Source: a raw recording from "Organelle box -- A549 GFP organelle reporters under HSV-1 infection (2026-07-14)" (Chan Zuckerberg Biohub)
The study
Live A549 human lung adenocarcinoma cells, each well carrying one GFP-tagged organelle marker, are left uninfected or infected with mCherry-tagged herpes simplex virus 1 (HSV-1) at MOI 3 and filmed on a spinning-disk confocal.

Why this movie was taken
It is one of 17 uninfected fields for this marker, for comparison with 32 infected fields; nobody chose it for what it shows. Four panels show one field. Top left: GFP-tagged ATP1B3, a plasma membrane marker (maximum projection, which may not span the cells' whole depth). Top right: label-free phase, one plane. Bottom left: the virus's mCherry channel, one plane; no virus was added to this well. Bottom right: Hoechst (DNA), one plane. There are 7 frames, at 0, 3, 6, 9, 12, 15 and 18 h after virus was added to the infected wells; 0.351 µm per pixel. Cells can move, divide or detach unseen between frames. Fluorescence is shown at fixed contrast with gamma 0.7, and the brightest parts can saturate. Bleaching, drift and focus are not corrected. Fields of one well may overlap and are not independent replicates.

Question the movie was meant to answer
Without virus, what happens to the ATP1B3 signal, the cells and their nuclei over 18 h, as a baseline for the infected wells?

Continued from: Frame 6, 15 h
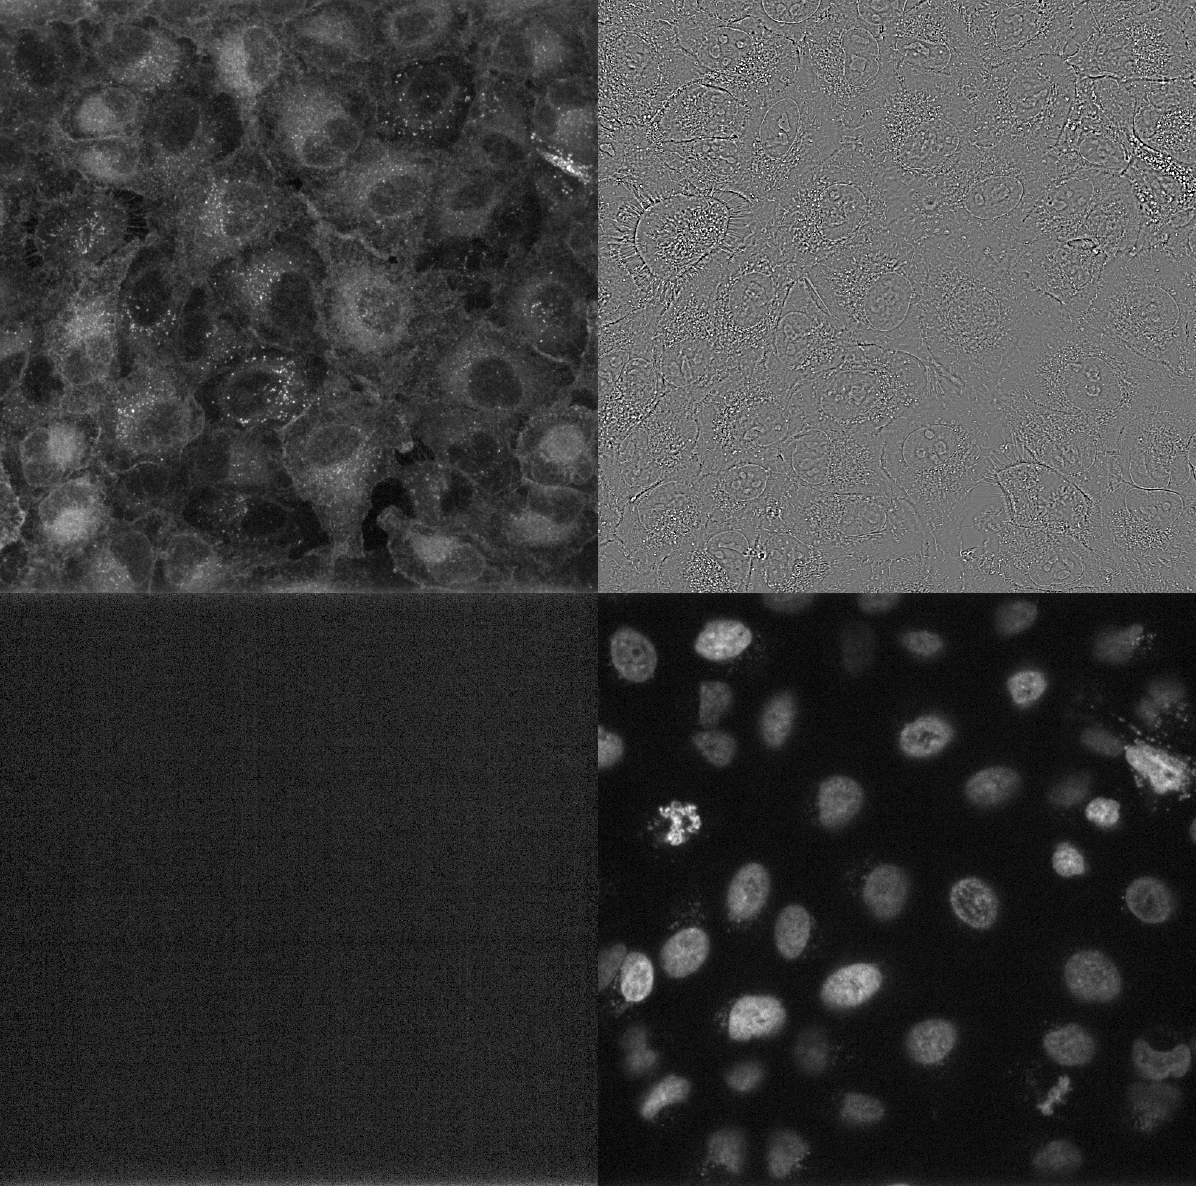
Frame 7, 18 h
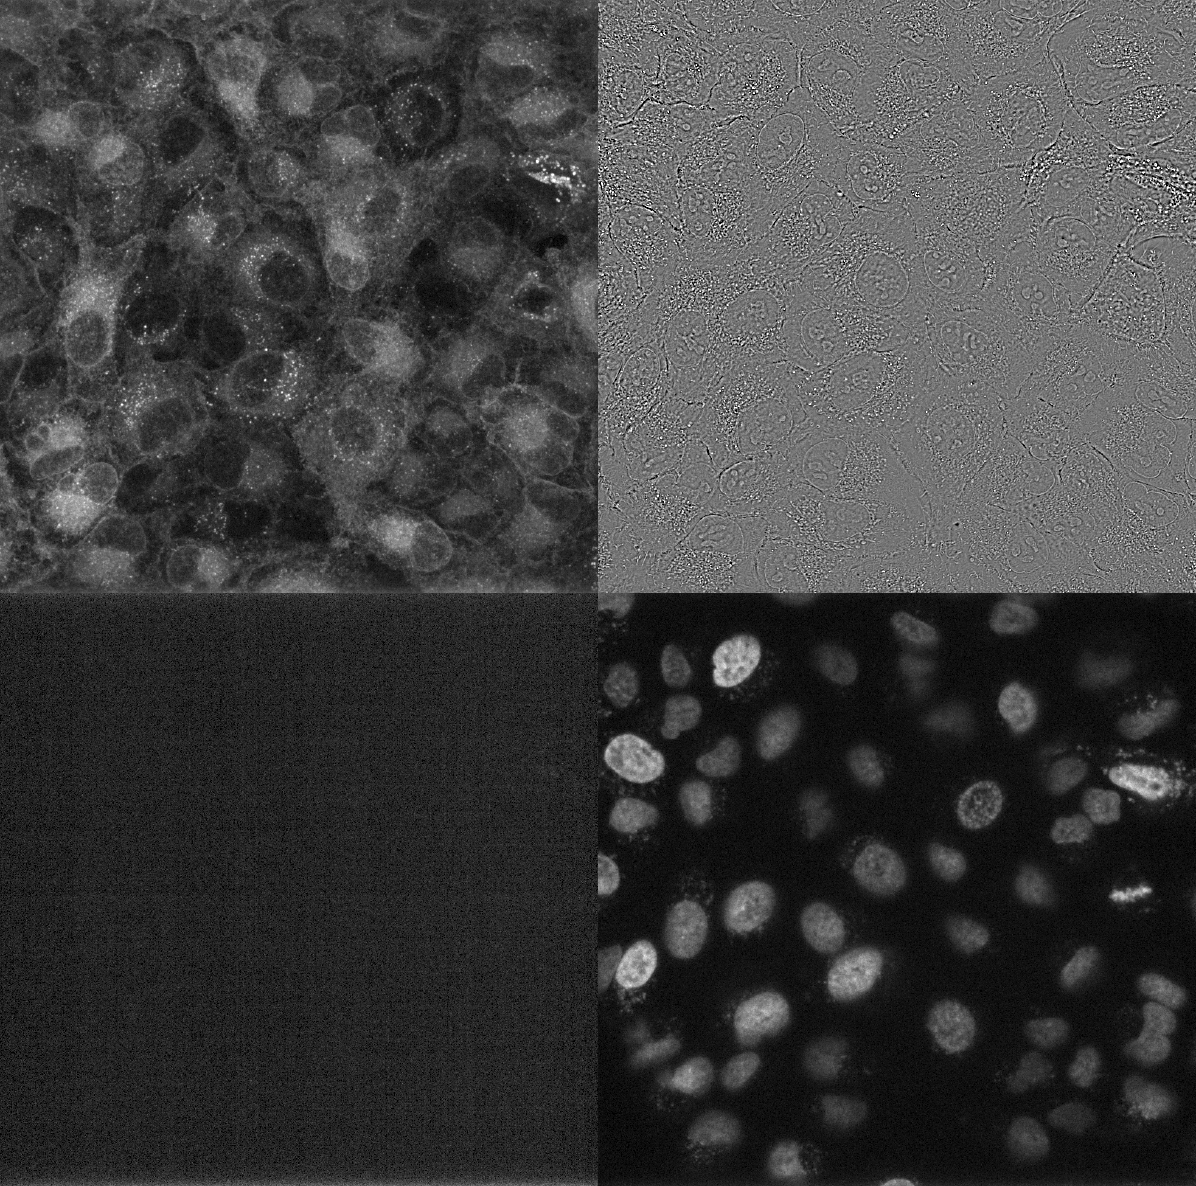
The cells have turned the gapped sheet into a crowded, nearly continuous layer, through migration at first and now largely division. The lower gap is closed, and about 55–60 nuclei are in view, up from about 45.

Paired nuclei replace both mitotic figures from 15 h, at the left and lower right. A speckled central nucleus has also given way to two smaller ones, so it was probably in prophase. A right-side cell has gone from interphase to an edge-on metaphase plate, ringed by ATP1B3 puncta, with a small opening beside it. The compact daughters near the former upper gap have larger, dimmer nuclei, consistent with chromatin decondensing.

More cells hold a compact ATP1B3 pool beside the nucleus, perhaps because crowded cells are narrower and taller, or because daughters are rebuilding Golgi and recycling compartments. Surface ATP1B3 persists, though crowding blurs individual contacts. The right-edge clumps and bright nucleus remain intact, weakening my suggestion of death. Those clumps now also give a faint but clear spot in the mCherry channel. Lysosomal residue such as lipofuscin, which is autofluorescent (PMC10740933), or bleed-through from very bright GFP would explain it better than virus. Elsewhere mCherry stays at background: this baseline includes mitotic rounding and variable puncta without virus.

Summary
ATP1B3 is the β3 subunit of the Na⁺/K⁺-ATPase. In other work, β subunits must pair with α before the pump can leave the ER for the cell surface (PMC8192048), and endocytosis returns it for recycling or degradation. Here, ATP1B3 marks contacts, free edges, a surface haze and internal puncta, so it shows both cell shape and traffic.

At 0 h the cells form a gapped sheet of about 30 interphase nuclei, with a quarter of the field open. From 3 to 9 h they spread and crawl into the gaps with broad lamellae, leaving about 5% open; one nucleus at the field's edge is probably in early mitosis at 6 h. At 12 h three cells are dividing, one on clear retraction fibres, with small openings beside them. At 15 h daughters appear and new cells condense their chromosomes. By 18 h about 55–60 nuclei crowd a nearly continuous layer, and one cell is in metaphase. ATP1B3 puncta and contacts lose sharpness mostly between 0 and 3 h and do not return to their starting contrast, and later more cells hold a compact pool beside the nucleus.

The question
The movie answers this partly. Without virus, the cells close the sheet (mainly 0–9 h), then divide and crowd (mainly 12–18 h), with no widespread rounding, detachment or death. Nuclei roughly double in number, though migration into the field contributes; most stay smooth, while many at 18 h are smaller and some are misshapen. ATP1B3 persists at the surface. Its signal per covered area falls to about 70% of the start by 15 h and is about 80% at 18 h, but the sum over the field ends close to where it began. Spreading therefore explains much of the early fall, while the doubling of nuclei means less signal per cell; bleaching and focus prevent a firm reading of protein amount. In three other uninfected fields the gaps also shrink, and signal per area at 15 h is 72–86% of the start. In two infected fields the gaps widen to more than half the field and the signal falls below 40%, so the baseline is clearly distinct. mCherry stays at background except for a faint spot over one cell's bright clumps at 15–18 h. Mitotic rounding, small openings, an early loss of sharp puncta and perinuclear ATP1B3 therefore cannot alone indicate infection. This is one field, sampled every 3 h.

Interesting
1. Clear divisions here gather from 12 to 18 h, after one probable mitosis at 6 h. Other uninfected fields show mitoses at 0, 3 and 9 h, so the cells are not tightly synchronised, and chance or local crowding may set the timing here. Confidence in late clustering is low, since brief mitoses fall between frames. Test with a FUCCI reporter, 10-minute imaging and more wells.

2. Compact ATP1B3 pools sit against indented nuclei, already in two cells at 6 h and in many, often small, cells at 15–18 h, whereas other cells carry scattered puncta. The pools could be Golgi or recycling compartments, and the puncta endosomes or lysosomes. I am confident of the two patterns, less so of their identity or of a link to division. Test with GM130, Rab11 and LAMP1 co-staining, and by tracking cells through division.

3. The right-edge cell or cells keep bright ATP1B3 clumps near a nucleus with Hoechst specks (6–18 h), and at 15–18 h the clumps also give a faint mCherry-channel signal. This suggests autofluorescent lysosomal residue, or bleed-through, so not all the clump signal need be ATP1B3. Confidence is low, as identity across frames is uncertain. Test with untagged cells, LysoTracker, a viability dye and a Hoechst-free control.

